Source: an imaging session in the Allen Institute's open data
# A few degrees of eye movement change which deep visual cortex neurons answer a familiar picture

Show a neuron in the visual cortex the same picture several hundred times and it will answer strongly on some showings and weakly on others. In a head-fixed mouse this variability is often put down to running, arousal or noise in the network. In the picture-driven excitatory neurons described here, a fifth of it on average, and more than half in some cells, came from where the eye was pointing.

This mouse ran for most of the session and shifted its eye sideways every few seconds. Shifts of a few degrees turned some cells nearly off and others on, while the average response of the population hardly moved. Those shifts also produced most of the differences in correlation among cells driven by the same picture, and much of what looked like cell-specific sensitivity to running. They changed the cells' picture preferences more than forty minutes of elapsed time did. Underneath lay a simpler circuit: sparse, stable, and scaled up or down by behavioural state and by repetition.

## The circuit and the experiment

The primary visual cortex receives the retinal image by way of the thalamus. Each of its excitatory neurons responds to particular patterns within a small patch of the visual field, its receptive field. That patch is fixed to the retina, so it slides across the scene whenever the eye moves.

The 151 neurons studied here lay in one plane, about 400 by 350 micrometres across and 375 micrometres deep. That is near the border between layer 4, the main target of the thalamus, and layer 5, a main source of cortical output. The cells carried the calcium indicator GCaMP6f, which brightens when a neuron fires, and were imaged 31 times a second. Responses are given as percentage brightening, after removal of the glow from surrounding fibres.

The mouse, a four-month-old female from the Allen Institute's Visual Behavior project, had been trained to lick for water when a repeatedly flashed picture changed. She had seen these eight natural scenes in 14 earlier sessions. On this day she only watched, with no reward. For an hour, a picture appeared for a quarter of a second every three quarters of a second. It changed 352 times, and 182 flashes were left out. Five minutes of grey screen came before and after, and ten repeats of a 30-second film ended the session.

She ran for 91% of the first 35 minutes of pictures, typically at about 35 cm/s, and for 44% of the remainder. A camera followed her eye. Eye angles below rest on an assumed camera scale and eye size, so their absolute values are approximate.

## 1. Each picture is carried by a handful of cells

Fifty-two cells, about a third, reliably brightened by more than 5% to at least one picture. I call these the picture-driven cells. The count depends on the threshold: 81 passed at 2% and 27 at 10%. Thirty-eight of the 52 answered just one picture, and each picture drove between 4 and 12 cells. Responses began 50 to 80 milliseconds after the flash and reached half height at a median of about 135 milliseconds.

Activity came as brief calcium transients. Among those larger than 20%, the median was 36% in size and a third of a second wide, and one in a hundred exceeded 200%. The median cell produced 1.4 a minute during the pictures, and the busiest tenth of cells produced 45% of them all. A repeated flash was followed by a transient in about five cells, against one or two when the flash was omitted.

This small cast was enough. While the mouse ran, the population's response to a single flash identified the picture 99.7% of the time, on trials not used to train the readout.

Such sparseness probably arises because a cell crosses its firing threshold only when the scene closely matches its receptive field. Imaging exaggerates it, since isolated spikes are often missed at this magnification (eLife, 2021, PMC8060029). A silent cell here means one without a large transient.

## 2. Eye position sets the size of the response

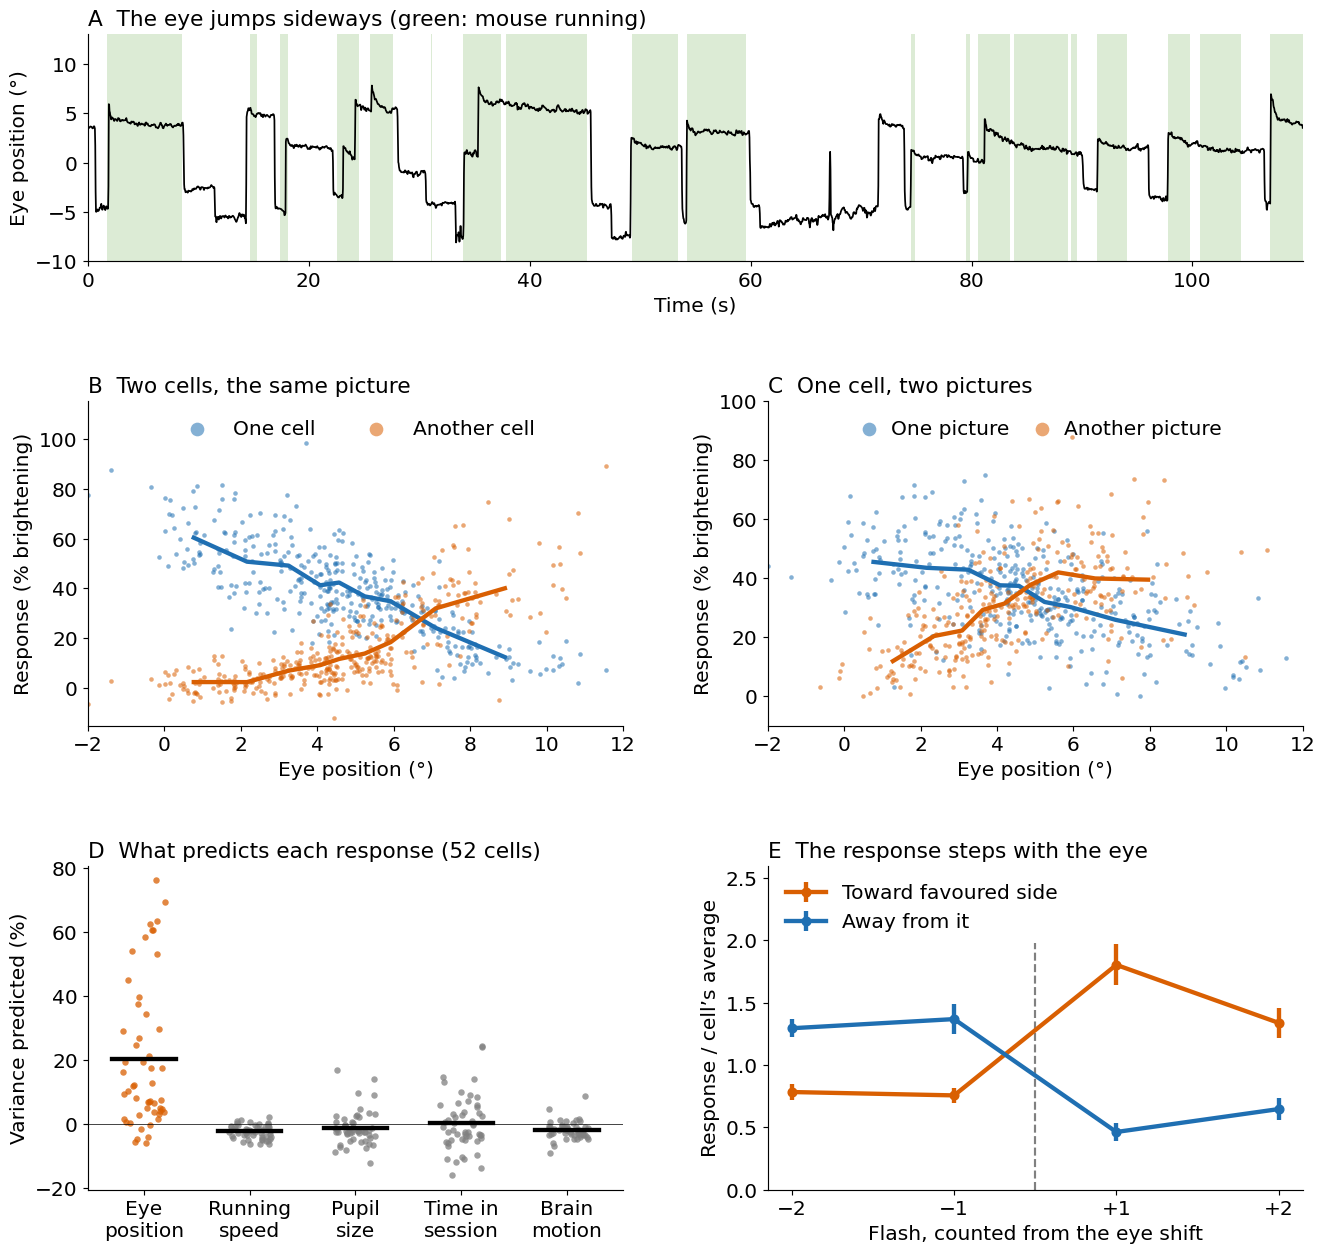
The eye made about 800 quick sideways jumps during the hour, with a median size near 6° (panel A). Most came at rest or as the mouse started or stopped. The eye sat about 6° further to one side during running than during rest. It also moved within running bouts, over a range of about 8°, and there its position was unrelated to speed. Running periods therefore show the effect of the eye with behaviour held roughly constant.

In those periods, horizontal eye position predicted on average 20% of the flash-to-flash variance in a cell's response to its best picture, on held-out trials, and 11% in the median cell. It predicted more than 10% in 27 of the 52 cells and more than half in nine, reaching 76% in one. The average was still 17% during uninterrupted running. Running speed, pupil size, time in the session and brain motion each predicted nothing on average (panel D). Not every cell was sensitive: several of the strongest responders barely depended on the eye.

Between the two ends of the eye's range, about 6° apart, half the cells changed their response more than twofold. They did so in both directions, even for the same picture (panel B). Of the 27 sensitive cells, 15 favoured one side and 12 the other. The mean response of the picture-driven cells was therefore nearly the same at both ends, 17% and 18%.

The change was immediate (panel E). When the eye moved toward a cell's favoured side between two flashes, the response rose from 0.8 to 1.8 times its average, then settled to 1.3. When the eye moved away, it fell from 1.4 to 0.5.

Two mechanisms could do this. The cells might receive a signal about the eye's position in its socket, which would scale all of a cell's responses in the same direction. Or the movement might simply bring a different piece of the picture into the receptive field. The evidence favours the second. Of the 14 cells driven by more than one picture, six clearly favoured opposite sides for different pictures (panel C). The population also revealed eye position from a single flash, with a correlation of 0.75, but a readout learned on seven pictures failed on the eighth (0.06).

Movement of the tissue is an unlikely cause, because a cell drifting out of focus would dim for all pictures alike. Receptive fields were not mapped, however, so the retinal explanation remains an inference.

## 3. The eye creates shared fluctuations and changes preferences that are otherwise stable

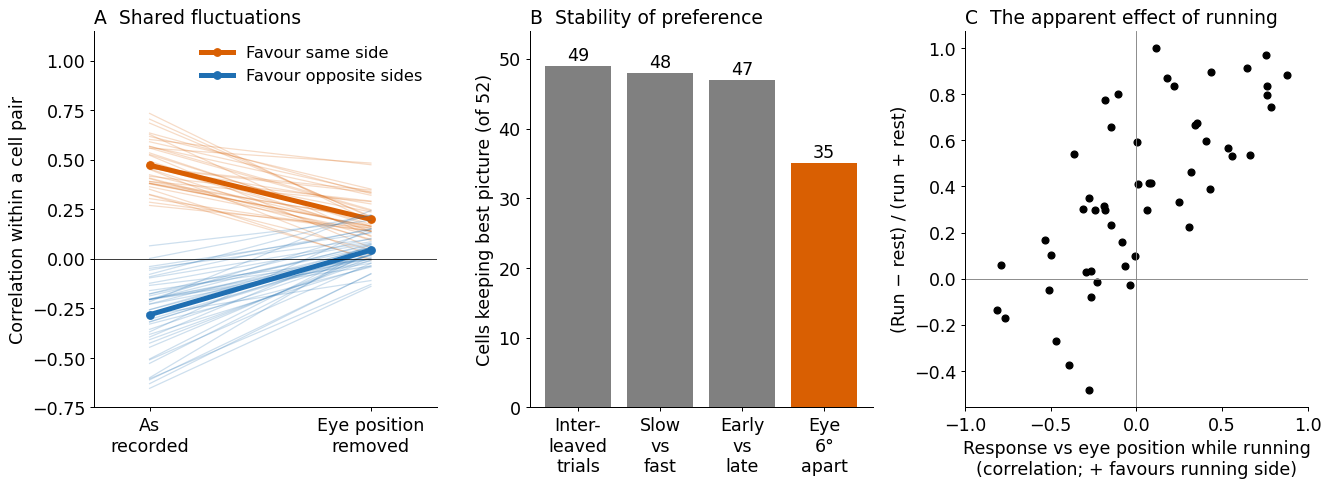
Cells that fluctuate together across repeats of a stimulus are often assumed to be connected, or to share an internal input. Here, pairs driven by the same picture had correlations ranging from strongly positive to strongly negative, and the sign followed their eye preferences (panel A). Among strongly eye-sensitive cells, 40 pairings that favoured the same side had a mean correlation of 0.47. The 45 that favoured opposite sides averaged −0.28, which could easily be mistaken for mutual inhibition.

With eye position accounted for, these values became 0.20 and 0.04. Across all 327 pairings driven by the same picture, the spread of correlations fell by more than half, whereas accounting for speed and pupil size changed nothing. The weak positive average, about 0.07, was not reduced. It may reflect true common input, or eye movements too fine for the camera. A preprint on marmoset visual cortex attributes nearly all shared variability there to tiny eye movements during fixation (bioRxiv, PMC13738441).

Preferences themselves were steady (panel B). Between the earliest and latest running trials, about 41 minutes apart, 47 of the 52 cells kept the same best picture. That is close to the 49 that agreed between interleaved sets of trials. Between the two ends of the eye's range, only 35 did, although about a third of those that switched had simply become almost unresponsive at one end. The whole pattern of responses, across cells and pictures, correlated at 0.94 over time but only 0.63 over eye position.

Picture identity largely survived this reshuffling. A readout trained at one end of the eye's range was still 89% correct at the other, against 99% at its own end. The probable picture is one of fixed receptive fields looking at a shifting scene, with enough overlap between positions to keep eight pictures apart.

## 4. Running raises the gain, but its apparent selectivity comes largely from the eye

Picture-driven cells responded 1.8 times as strongly during running as during rest. At first sight they differed enormously, with some almost silent at rest and others unaffected or even stronger.

Because the eye sat to one side during running, each cell's eye preference predicted its apparent running preference, with a rank correlation of 0.75 (panel C above). The 16 cells that clearly favoured the running side typically kept only 20% of their response at rest. The 15 that favoured the resting side typically kept about all of it, as the better eye position made up for the lower gain.

When running and rest were compared at matched horizontal eye positions, that relationship fell to 0.15. The gain itself remained. It was still 1.8-fold, and 50 of the 52 cells now responded more during running. It was somewhat smaller, 1.5 to 1.6, when the eye's height was also matched or when cells were chosen equally on running and resting trials. The eye thus explains much of the diversity between cells and little of the average increase.

Arousal probably accounts for part of that increase. Running responses were 1.4 times those at rest with a wide pupil, and 2.2 times those at rest with a constricted pupil. Picture identification fell in the same order, from nearly perfect during running to 87% and 71%, although the readout was trained mostly on running trials. Rest came mainly late in the session, but running responses were almost undiminished by then, which argues against fading of the signal.

Enhancement by locomotion is well established in mouse visual cortex. It is usually attributed to neuromodulators acting partly through inhibitory interneurons, though a simple release from inhibition does not fit all the evidence (eLife, 2016, PMC5030095; Neuron, 2018, PMC5946730). This session suggests that such a mechanism may act more uniformly than the raw responses imply.

## 5. A new picture restores the response, and a new eye position does so in part

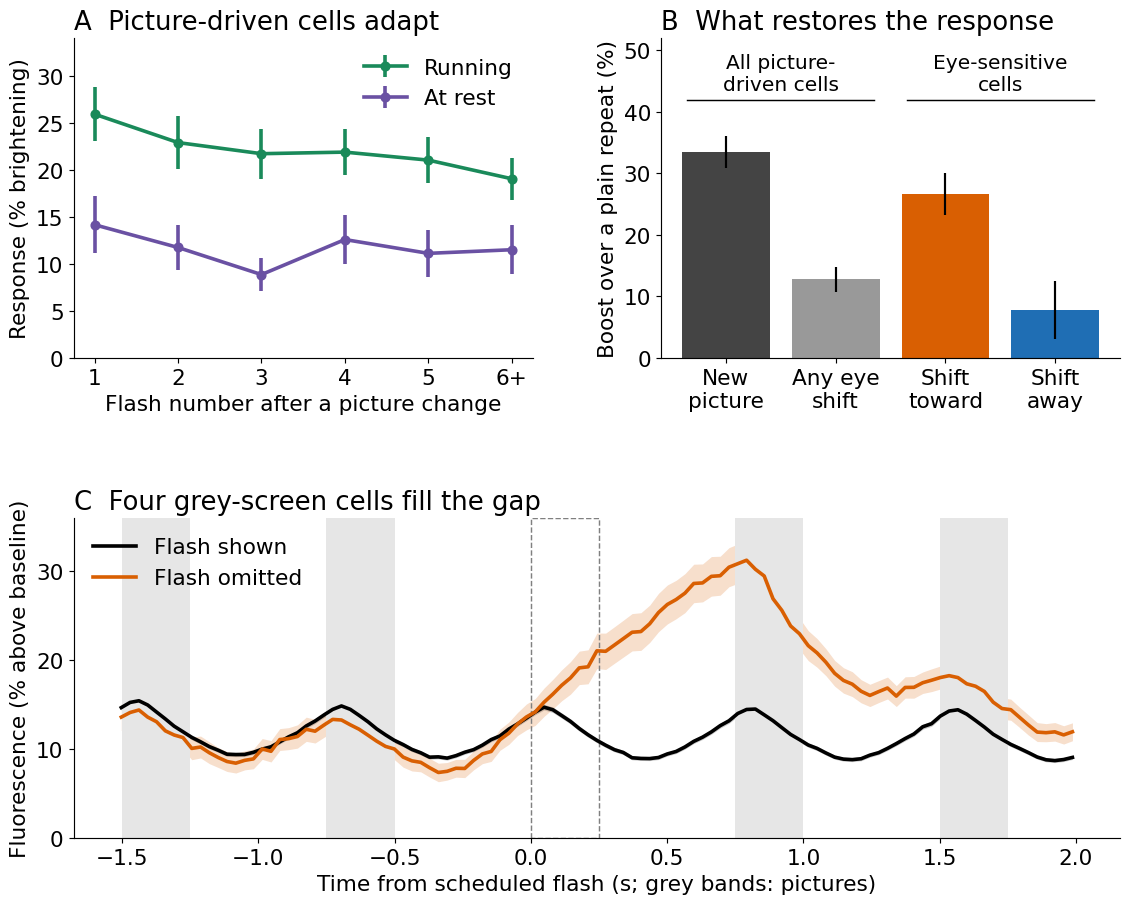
As is usual in this protocol, responses shrank with repetition. The first flash of a picture evoked 1.5 times the brightening of the sixth and later flashes, and 44 of the 52 cells showed a decline. The fading glow of the previous flash exaggerates this ratio. Allowing for that glow, as the figure does, it was about 1.35 (panel A), while estimated firing, which emphasises large responses, put it near 2. Allowing for eye position left it unchanged.

The mouse still noticed the changes, although they earned her nothing. When running, she slowed from about 35 to 23 cm/s within roughly half a second. The cortical boost also appeared when she was already still, so braking cannot be its only cause, though it may be weaker at rest (1.23 against 1.36).

An eye jump also gives each receptive field something new to look at, so it might be expected to reset adaptation. On average it did so only partly (panel B). Shifts larger than 3° raised the response to a repeated picture by 13%, against 33% for a real change. In eye-sensitive cells, however, a shift toward the favoured side gave 27% more than steady viewing from that same position, close to the 31% these cells gained from a new picture. A shift away gave only 8%.

Depression of recently used synapses is a leading explanation for adaptation in this task (PLoS Computational Biology, 2021, PMC8480767). My guess is that a shift recruits fresh inputs mainly in the cells it brings onto a better part of the picture, whereas a different picture does so in nearly all the cells it drives. To a single cell, an eye movement can then look much like a change in the world.

## 6. Cells that answer a missing flash seem to be recovering from suppression

Only about five cells brightened significantly when a flash was omitted, and two of them dominated. Even those two gave a large rise on only 20 to 30% of omissions, nearly always during running. The four largest average rises, one of them too erratic to be significant, belonged to the four cells that were most active on the prolonged grey screen. Across the whole population, though, activity on grey did not predict the response to an omission.

The timing of these four cells argues against a signal of surprise (panel C above). Flashes suppressed them on average, and they recovered during each grey interval. Their estimated activity had already risen about sixfold from its low point by the moment the next flash was due. If the flash came, it cut them off within about a tenth of a second. If it did not, three of them kept brightening until the following one.

The simplest mechanism is a steady drive that each picture interrupts through inhibition. Electrical recordings in the same task likewise found that cortical firing ramps through an omission without a break (Science Advances, 2025, PMC12094227). One observation goes beyond simple recovery: late in the gap, those three cells reached more than twice their long-run grey-screen activity. A rebound from inhibition could explain this, but so could a learned expectation of the next flash.

## 7. Activity on grey or to pictures says little about a cell's other responses

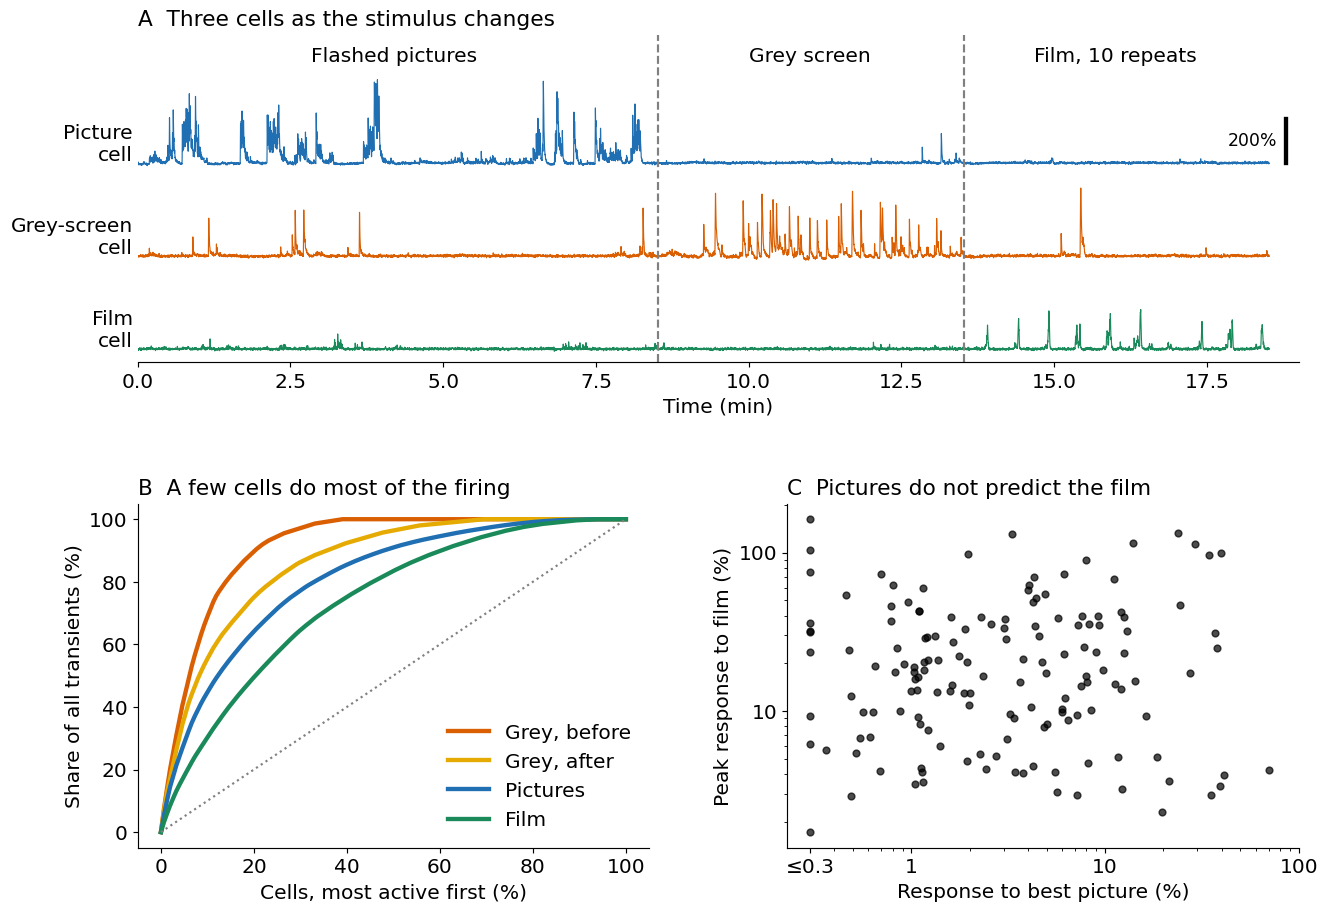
Some cells were active almost only during the pictures, the grey screen or the film (panel A shows three clear examples). Without a stimulus, the circuit was very quiet. In the first five minutes of grey, 92 of the 151 cells produced no transient, even though the mouse ran almost throughout. In the second grey period, when she mostly rested, 46 were silent. Mean rates were 0.9 and 1.4 transients a minute, against 3.1 during the pictures.

Spontaneous activity was concentrated in a few cells (panel B). Fifteen produced 56% of it, and the ranking of cells was moderately preserved across the intervening hour (rank correlation 0.56). Such a lasting order probably reflects differences in excitability or steady input.

This activity bore only a faint resemblance to the picture code. Picture-driven cells were no more active on grey than the rest, at 1.1 against 1.2 transients a minute. Pairs sharing a best picture were only slightly more correlated on grey than other pairs, 0.025 against 0.017. Ten minutes of such sparse activity gives noisy estimates, so weak shared structure could have been missed.

The film showed that most cells outside the picture-driven group were nonetheless visual. Judged by their peak response, it drove 91 cells at repeatable moments, including 60% of the picture-driven cells and 61% of the others. The size of a cell's best picture response did not predict its film response at all (panel C; rank correlation 0.01). Cells recruited only by the film went from a median of 0.2 transients a minute on the preceding grey screen to 2.4. Eight still pictures probably just failed to contain what those cells respond to. Only 39 cells met the criterion for neither stimulus.

## What this adds up to

In this patch of cortex, the picture and the eye's position together chose which few cells responded. Running, arousal and recent repetition then scaled that response, each by a factor of up to about two. A small, largely separate set of cells tended to become active when the pictures paused.

These measurements come from one plane in one mouse, on a day when she ran and moved her eye a great deal. The eye's contribution may be smaller in a calmer animal, and the synaptic explanations were not tested. Other work has shown that changes in running and arousal can pass for drift in the visual code (eLife, 2022, PMC9481246). Here a further cause was at work: the picture on the screen stayed the same, but the picture on the retina did not.

